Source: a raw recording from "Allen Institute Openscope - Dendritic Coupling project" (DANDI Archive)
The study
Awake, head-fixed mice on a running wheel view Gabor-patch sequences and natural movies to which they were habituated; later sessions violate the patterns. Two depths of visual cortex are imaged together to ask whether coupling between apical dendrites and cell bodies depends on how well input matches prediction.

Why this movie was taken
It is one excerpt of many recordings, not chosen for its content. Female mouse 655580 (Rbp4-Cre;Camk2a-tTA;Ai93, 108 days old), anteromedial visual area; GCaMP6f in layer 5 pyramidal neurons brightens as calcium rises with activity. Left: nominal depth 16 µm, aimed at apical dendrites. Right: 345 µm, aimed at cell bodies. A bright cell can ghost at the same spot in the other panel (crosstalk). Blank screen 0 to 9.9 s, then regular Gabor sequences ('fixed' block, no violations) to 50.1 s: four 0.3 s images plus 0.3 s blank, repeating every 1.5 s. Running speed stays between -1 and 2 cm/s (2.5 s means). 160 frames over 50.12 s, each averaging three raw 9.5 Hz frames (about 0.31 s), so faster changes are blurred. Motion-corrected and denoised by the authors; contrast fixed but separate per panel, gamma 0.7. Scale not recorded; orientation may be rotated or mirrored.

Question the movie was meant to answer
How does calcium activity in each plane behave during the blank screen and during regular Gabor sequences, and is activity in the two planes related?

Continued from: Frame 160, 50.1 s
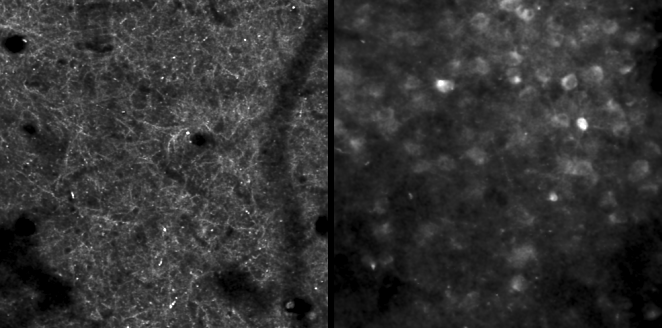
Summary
Layer 5 pyramidal neurons fire from somata in the deep plane, and their apical tufts branch near the pia. GCaMP6f reports calcium at both levels, though the trunks joining them are not imaged. During the blank screen, activity was spontaneous: branch sets lit at 0.6 to 1.6 s and 3.8 to 4.4 s, and an oval soma fired repeatedly. During the Gabors, most activity was sequential, with individual neurons bursting for about a second or less. This was broken by broader tuft events at about 13.6, 23.0 and 43.2 s and smaller ones (27.7, 35.3, 38.5, 42.6 s). Their branches rose and faded out of step, suggesting several tufts. An upper-group soma burst at 12.9, 23.3 and 28.1 s, each time with or just after the same tuft segments. Other somata burst without clear tuft partners, as at 30.9 and 36.9 s. A compact, filled cell that peaked at 6.0 s reached its brightest level at 49.8 to 50.1 s.

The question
The movie answers partly. Both planes were active at similar rates during the blank and the Gabors; the three broadest tuft events came only during the Gabors, but that period is four times longer and the blank-screen events were nearly as extensive. Somata showed no detectable locking to the 1.5 s sequence, whereas responses added artificially to a quarter of the cells were detected; tuft events are too few to exclude weak locking. The planes are related: particular tuft segments lit repeatedly with particular somata (13.6 and 24.0 s; 13.9 and 32.5 s; 27.7 and 33.4 s; 12.6, 23.0 and 28.1 s), more closely than when the traces were shifted in time. Yet strong somatic bursts lacked tuft partners and some branch sets lit without strong somata (34.7, 35.3, 38.5 s). In primary visual cortex almost all layer 5 tuft events also appear in the soma, while about 40% of somatic events fade before the tuft [PMC6974354], so unpartnered branches here probably belong to somata outside the field. The direction of coupling and any effect of prediction remain unanswered: parentage is inferred, sampling is coarse and no violations occur.

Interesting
First, a blurred lower soma was active at 13.2 to 13.9 and 24.0 s, and the same four scattered tuft segments peaked both times. They are the movie's best candidate for one neuron seen at both ends. Confidence is moderate: the segments were picked after the fact and only two events are shared. A longer recording, then tracing the trunk between the planes, would test it.

Second, segments beside the upper part of the large vessel lit at 12.6, 23.0 and 28.1 s, with a small upper-edge soma, and an upper-group soma burst in the same sample or the next. The tuft may help drive the burst, or all may share an input. Its bursts also steepened within 0.3 s of a sequence start, in three of 27 sequences. Confidence is moderate for the order, low for cause and phase. Faster imaging and more sequences would test both.

Third, the compact filled cells are not all inert: one rose at 6.0, 18.9 and 49.8 s and another at 2.8, 30.6 and 34.4 s, while others held steady. They may carry excess indicator yet retain changing calcium. Confidence is moderate. Targeted electrophysiology and a calcium-independent marker would test this.

